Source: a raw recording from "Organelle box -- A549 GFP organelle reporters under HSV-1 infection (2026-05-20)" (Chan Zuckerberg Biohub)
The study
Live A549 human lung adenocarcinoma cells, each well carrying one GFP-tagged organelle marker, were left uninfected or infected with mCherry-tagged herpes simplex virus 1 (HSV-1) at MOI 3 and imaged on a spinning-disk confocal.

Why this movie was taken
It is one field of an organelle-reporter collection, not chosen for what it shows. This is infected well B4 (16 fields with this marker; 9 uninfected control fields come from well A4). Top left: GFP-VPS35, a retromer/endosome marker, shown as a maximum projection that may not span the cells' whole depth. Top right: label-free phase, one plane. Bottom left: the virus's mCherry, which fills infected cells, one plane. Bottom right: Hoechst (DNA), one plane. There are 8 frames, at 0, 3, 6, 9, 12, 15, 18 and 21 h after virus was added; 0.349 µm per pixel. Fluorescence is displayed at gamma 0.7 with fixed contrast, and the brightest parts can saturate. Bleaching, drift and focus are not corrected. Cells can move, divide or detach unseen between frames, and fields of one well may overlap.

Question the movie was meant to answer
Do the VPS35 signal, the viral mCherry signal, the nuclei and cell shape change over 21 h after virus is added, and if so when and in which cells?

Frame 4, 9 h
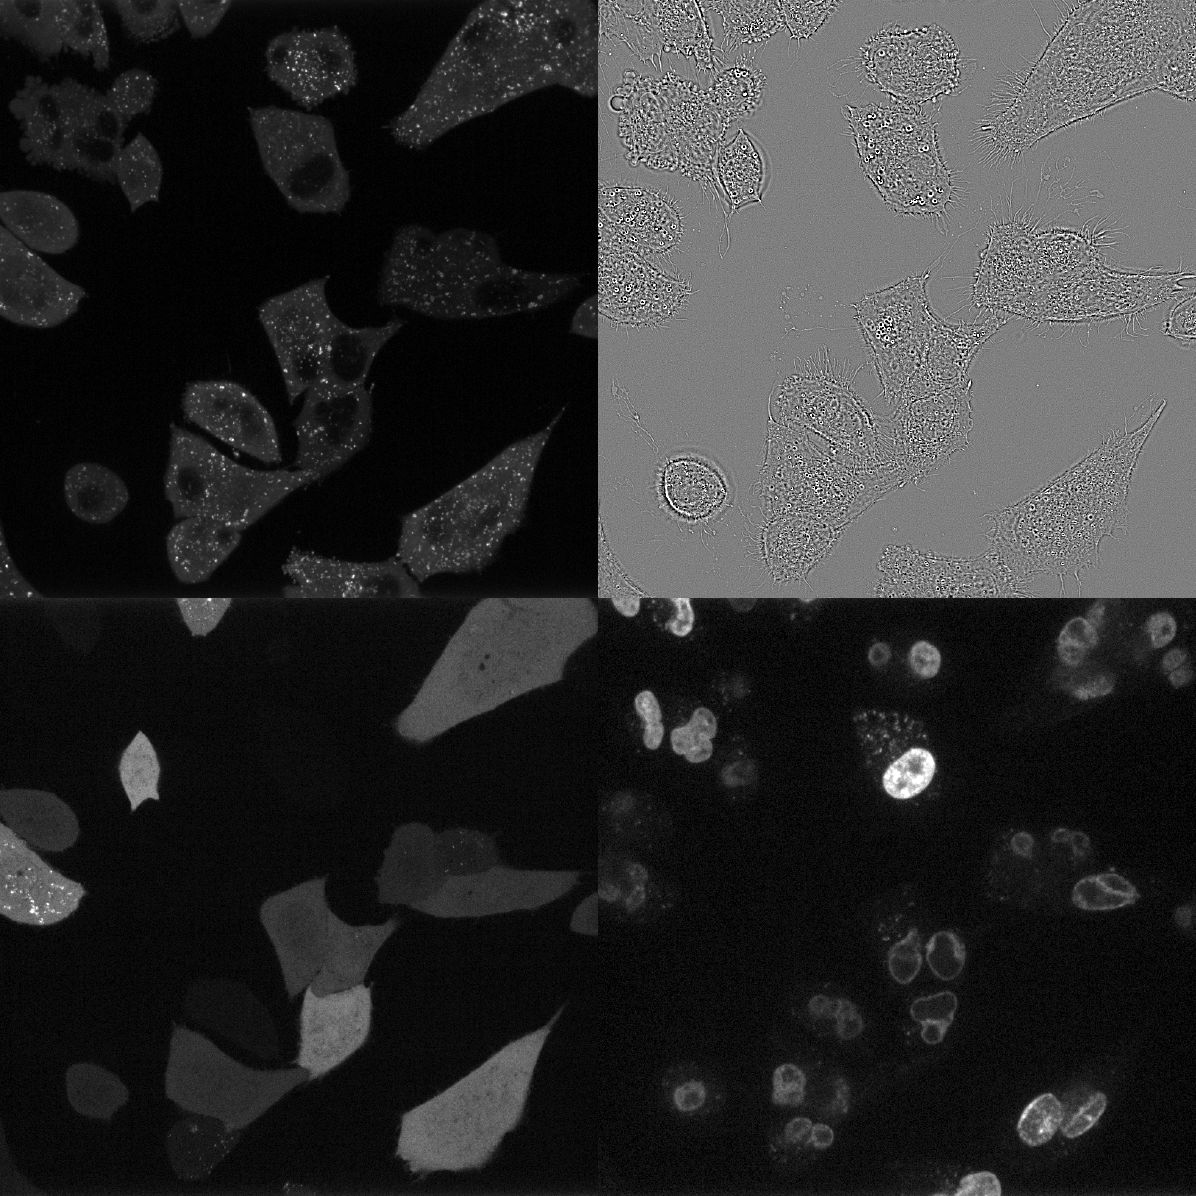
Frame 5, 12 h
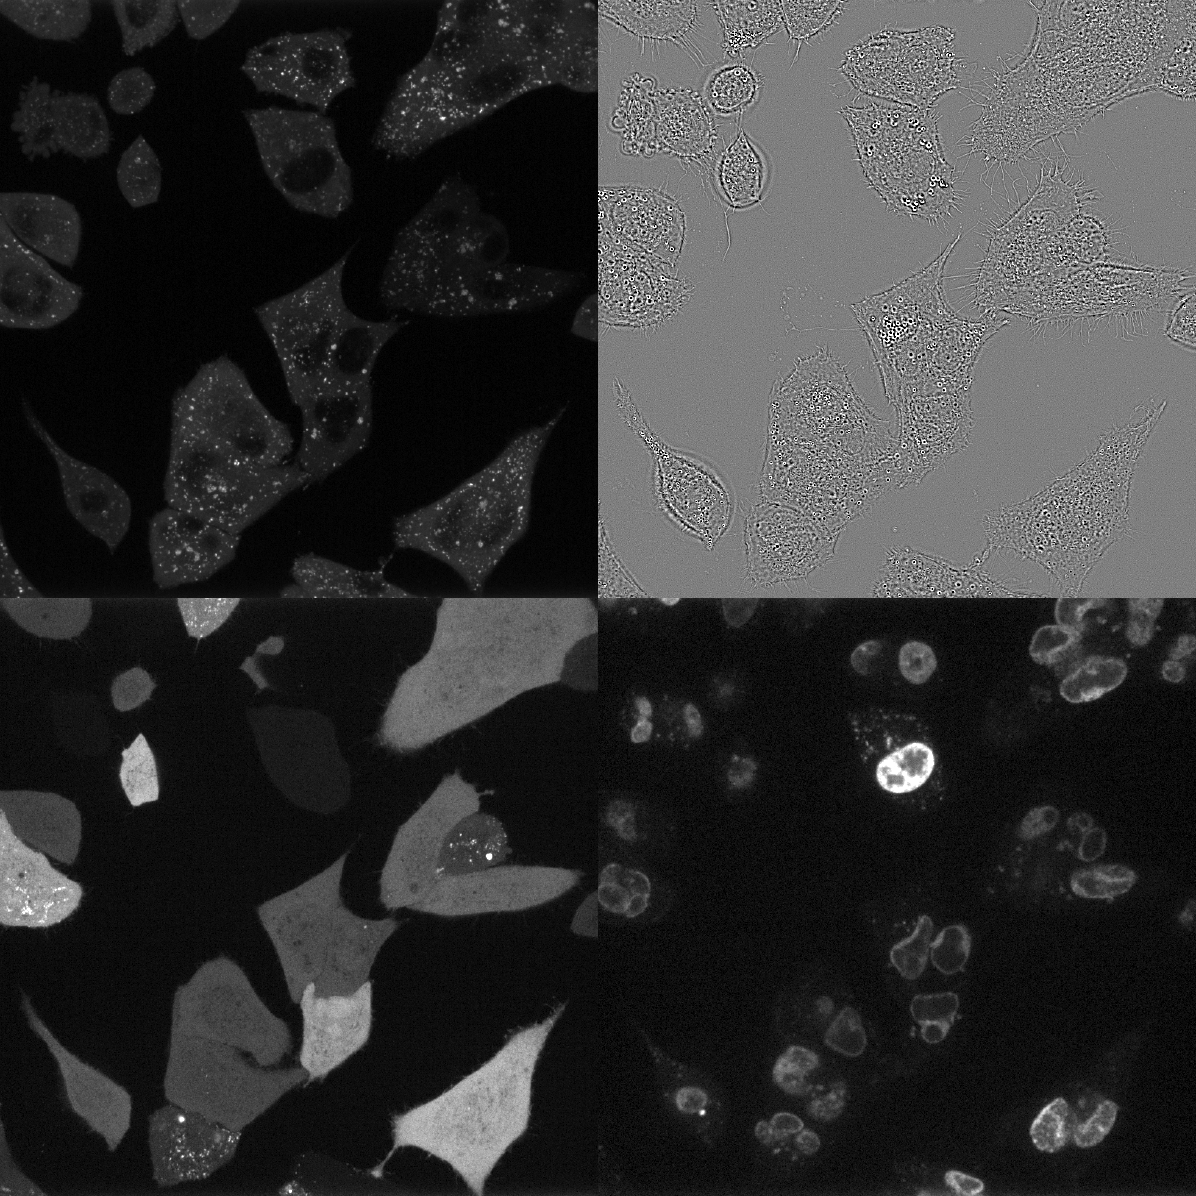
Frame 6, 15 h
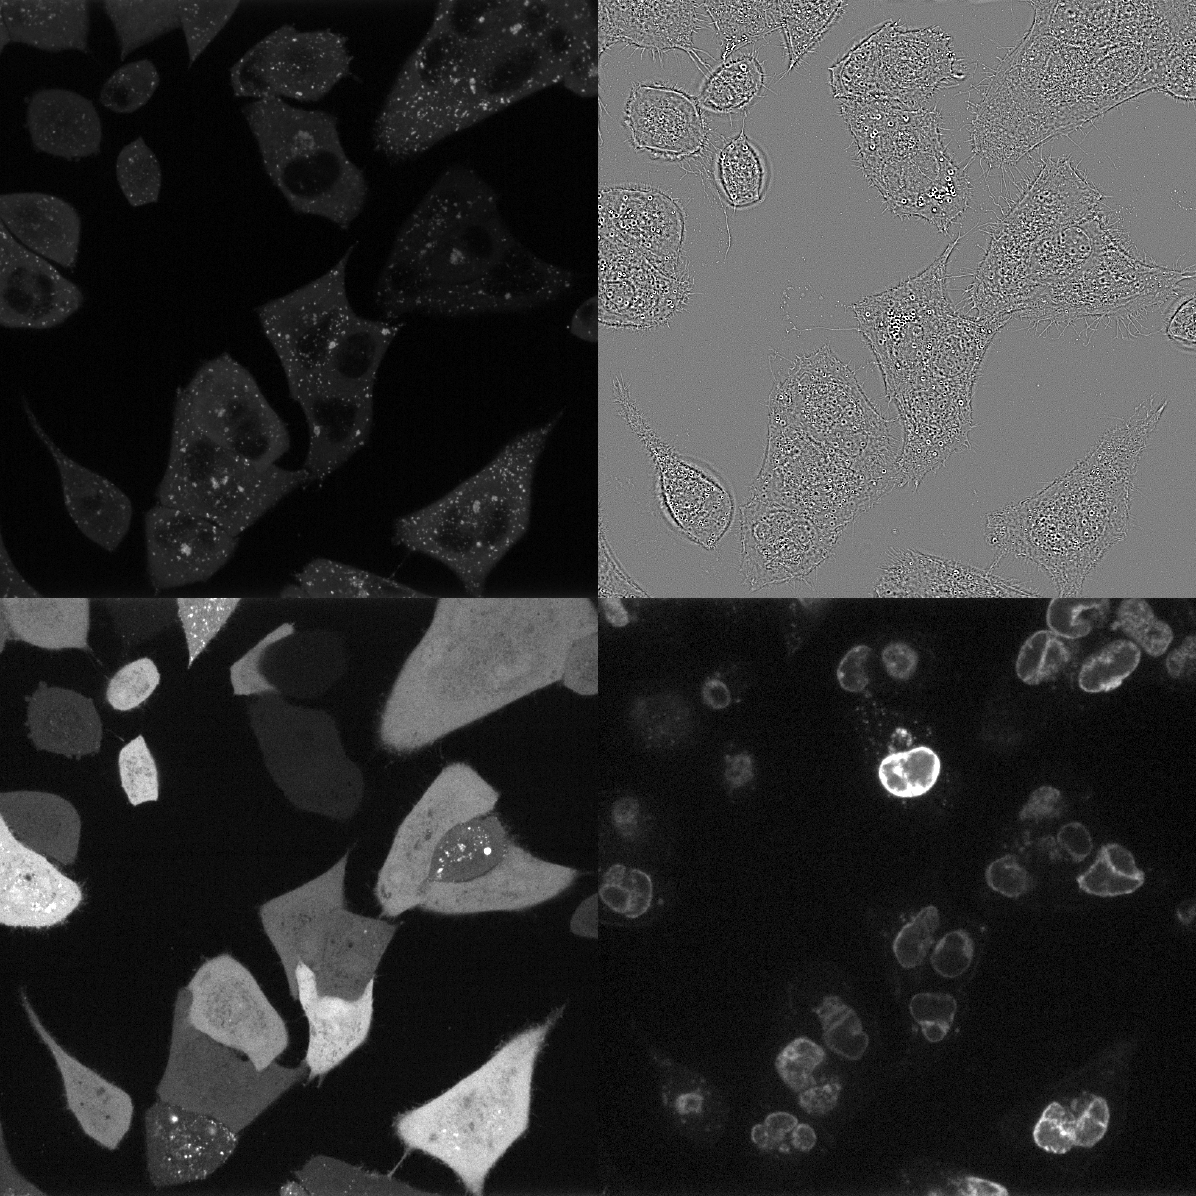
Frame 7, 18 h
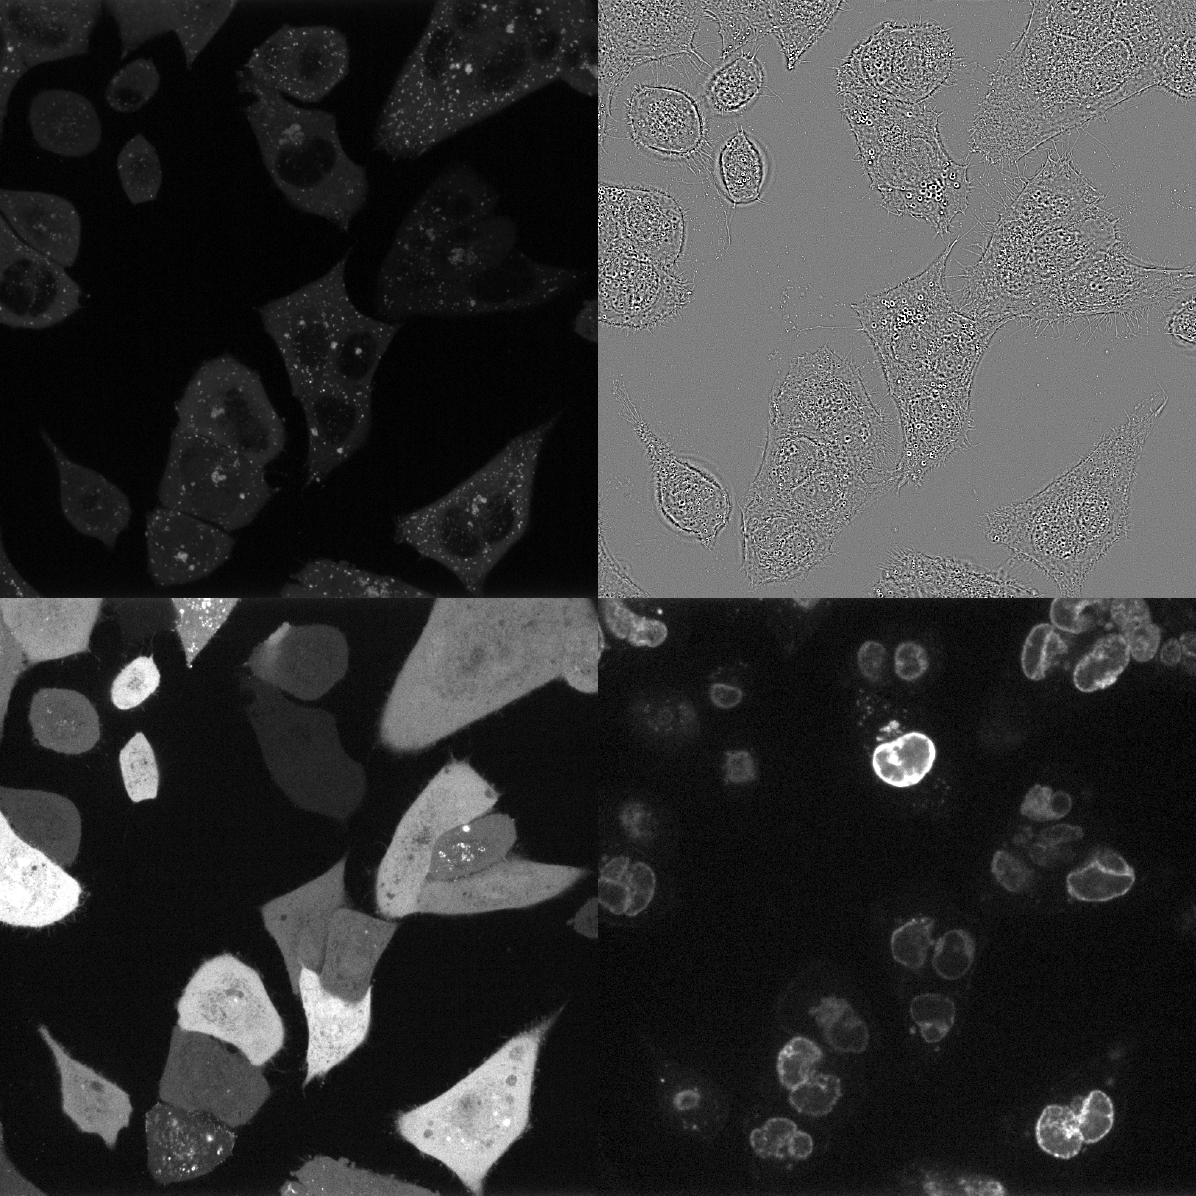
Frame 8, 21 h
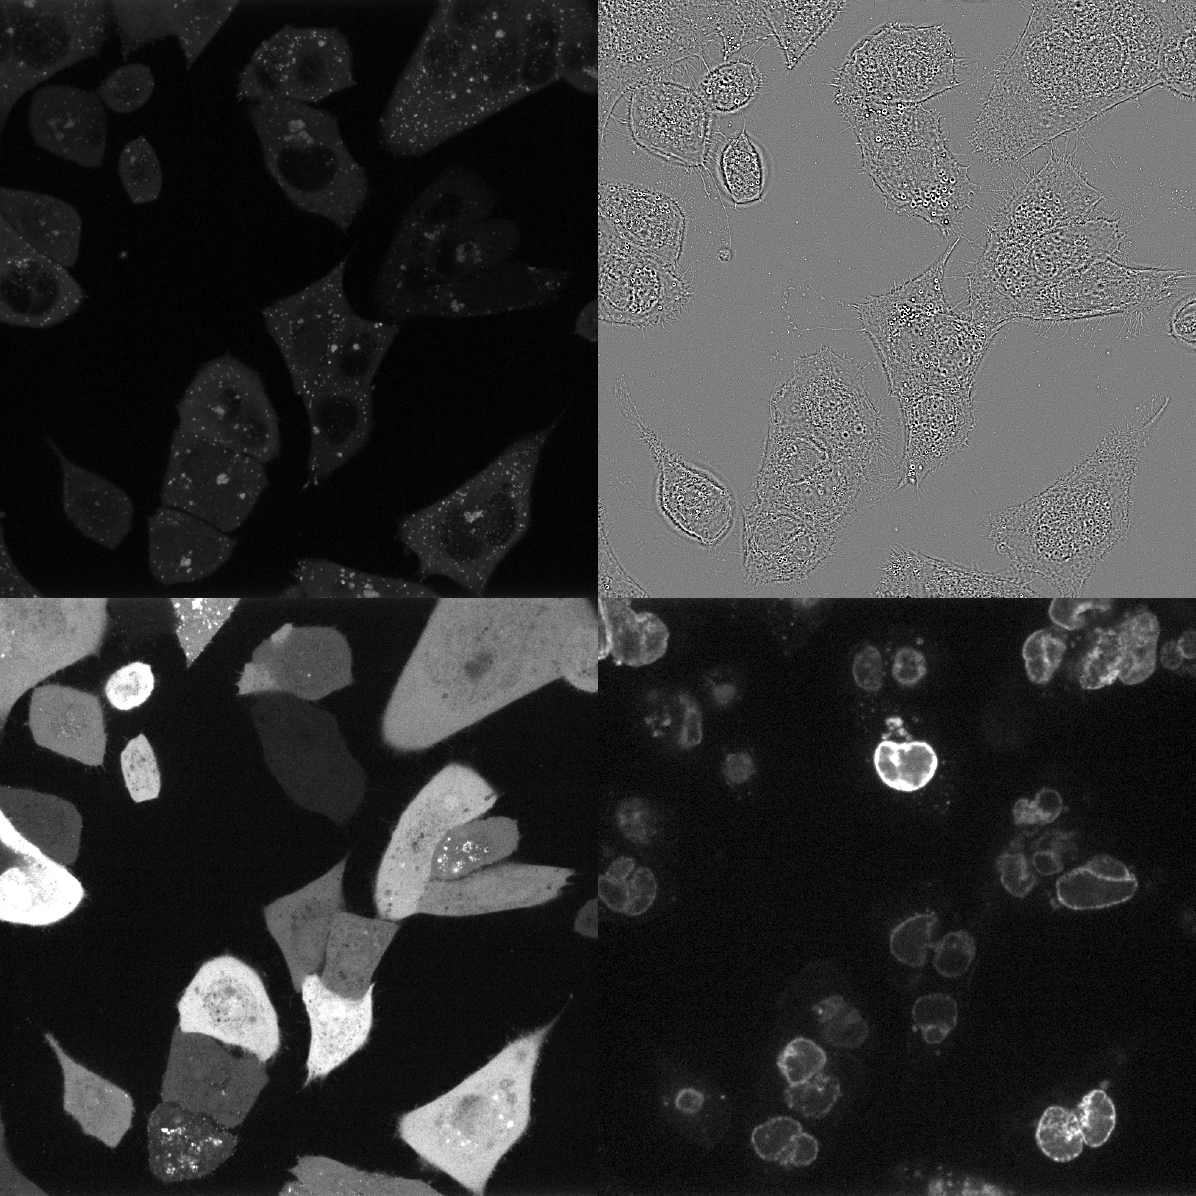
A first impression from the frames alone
Near-complete chromatin marginalization in a cell whose viral mCherry stays very low and levels off. Seen: the nucleus is filled and textured at 9 h, has large voids at 12 h, is mostly void at 15 h and is a bright indented rim by 21 h, while mCherry stays dimmer than in almost every neighbour and does not rise clearly after 15 h. Known: in other HSV-1 work, expanding replication compartments push host chromatin outward. Inference: viral DNA replication may run nearly to completion with little output of the tagged protein. Possible causes are a poorly expressing or mutant genome, loss of the tag, early translational block, or a reporter whose level reflects something other than genome load. This cell suggests mCherry brightness is an unreliable proxy for infection stage.

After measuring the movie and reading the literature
Hollowed nucleus with a faint viral reporter
In one of 58 measured nuclei from herpes-infected lung cells, the DNA was pushed to the nuclear edge about as much as in a typical infected cell, yet the red viral reporter stopped rising at roughly an eighth of the median brightness.

The claim kept is narrow: in 1 of 58 segmented nuclei at 21 h (four infected fields, one well, fields may overlap), chromatin was displaced as much as in a typical infected cell while the viral reporter stayed lowest of all. Tests of cause could not be run: no viral DNA or untagged viral protein was imaged.

HSV-1 replicates in nuclear compartments that press host chromatin outward. Here the nucleus is filled until 6 h, has small voids at 9 h, large ones at 12 h, and by 15-21 h is a bright indented rim crossed by a chromatin strand. mCherry is absent to 6 h, detectable at 9 h, then 6.5, 10.9, 11.2 and 11.1, against a median of 92 at 21 h.

A second look removed much of the strangeness. The first rim ratio put this nucleus top, but that ratio favours bright nuclei. After local background correction its void fraction, 0.52, is 34th of 58 and at the infected median of 0.54; controls sit at 0.07. Levelling off is common: 18 of 35 tracked nuclei rise by 10% or less after 15 h. Hollow nuclei at low mCherry occur early elsewhere, in passing. Field B6 holds cells that level off at 17-24 with voided nuclei, and a frame-cut cell in this field sits near 10. The target is thus the end of a tail. Late start does not explain it: the cell above starts later and reaches 43.5.

I infer low reporter output in a productive infection, perhaps from few genomes (60%). The ordinary void size argues somewhat against that and for a faulty or silenced reporter (22%). Exceptional Hoechst load is a further candidate (12%), although mCherry does not follow Hoechst across nuclei.

Could the data format have made it? mCherry and Hoechst are single planes, not projections, so total mCherry is unmeasured; but brighter touching cells in the same plane make a fourfold or greater focus error unlikely. Hoechst saturation affects the rim, not the dim mCherry. Three-hour sampling cannot order void opening and reporter onset.

Brightness as a poor guide to nuclear stage has limited support: void fraction and mCherry correlate weakly at 12-15 h (rho 0.31, 0.26) and not at 18-21 h, and the automatic measure makes errors. The nearest known work finds only a moderate link between CMV-mCherry and initiating genomes, while sorted dim populations carry less viral DNA and ICP4-low cells lack compartments. What remains new is one cell in which both readouts were followed; I found no paper plotting void size against reporter per cell.

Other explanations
1. Reporter-specific loss (damaged, silenced or missing mCherry cassette, otherwise normal virus), 22%. Fits median hollowing with low mCherry. Not separable here; needs an untagged late protein. The construct is not stated; 'fills infected cells' suggests a free reporter, so 'tagged protein' is an assumption.
2. Host or dye effect, 12%. The target has the brightest Hoechst at 15 h (135, next 88). Against: mCherry does not track Hoechst across nuclei (rho -0.12 to 0.16), and a nucleus at 127 had mCherry 44 at 21 h. No other cell carried that load throughout, so it is not excluded.
3. Single plane or shading, 3%. mCherry and Hoechst are single slices, so total mCherry is unmeasured. Against: sharp cell outline, nuclear and approximate whole-cell means agree, touching cells in the same plane are at least 4 times brighter.
4. Chromatin change without replication (stress, death), 3%. Against: swelling, no fragmentation, cell stays spread, not seen in two control fields.
Late onset alone is rejected: the upper neighbour was at 5 at 15 h and reached 43.5 at 21 h.

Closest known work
Nearest: PMC5161387 (opened, passages). HSV-1 with CMV-mCherry in single cells: wide brightness range, stable ranking, moderate link to number of initiating genomes and to a late protein. What is left as new: chromatin hollowing followed in the same dim cell, in one cell.
PMC12153267 (opened, passages): HeLa sorted by late Us11-Venus. Viral DNA rises 57.8-fold from f1 to f3 and 5.2-fold from f3 to f6; no nuclear void measure in passages read. Dim cells as populations carry less viral DNA.
PMC6570482 (opened, passages): ICP4-negative or diffuse-ICP4 cells lack replication compartments at 5 h, unlike this cell; it also reports wide expression variation among highly infected cells.
PMC6832731 (opened, passages): marginalization accompanies compartment growth and swelling; no reporter comparison in passages read.
PMC7948757 (opened, passages): stages infection by reporter localization; juxtanuclear endosome clustering resembles the VPS35 change.
PMC5676043, PMC10901367 (opened, passages): cell-to-cell variation in HSV-1 expression or kinetics; no void measure in passages read.
PMC5378911, PMC5671993 (abstract only): marginalization; onset can vary by >3 h.

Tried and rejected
Late onset alone: rejected. Plateau as peculiar to this cell: rejected. Target as the most hollow nucleus: rejected after local-background correction (34th of 58 by void, 9th by ratio). Target as the only dim cell: rejected. mCherry saturation: rejected. Hoechst brightness as a general suppressor: no correlation, not excluded at this extreme. Discarded: whole-cell mask in a check leaked into background; a check mask partly merges with a neighbour at 15-18 h; background SD in a check included cells and was replaced by a check. Several dim regions listed in a check are edges or halos of bright cells, not dim cells. Juxtanuclear Hoechst grains overlap VPS35 (r 0.37-0.89) but bleed-through was not excluded.

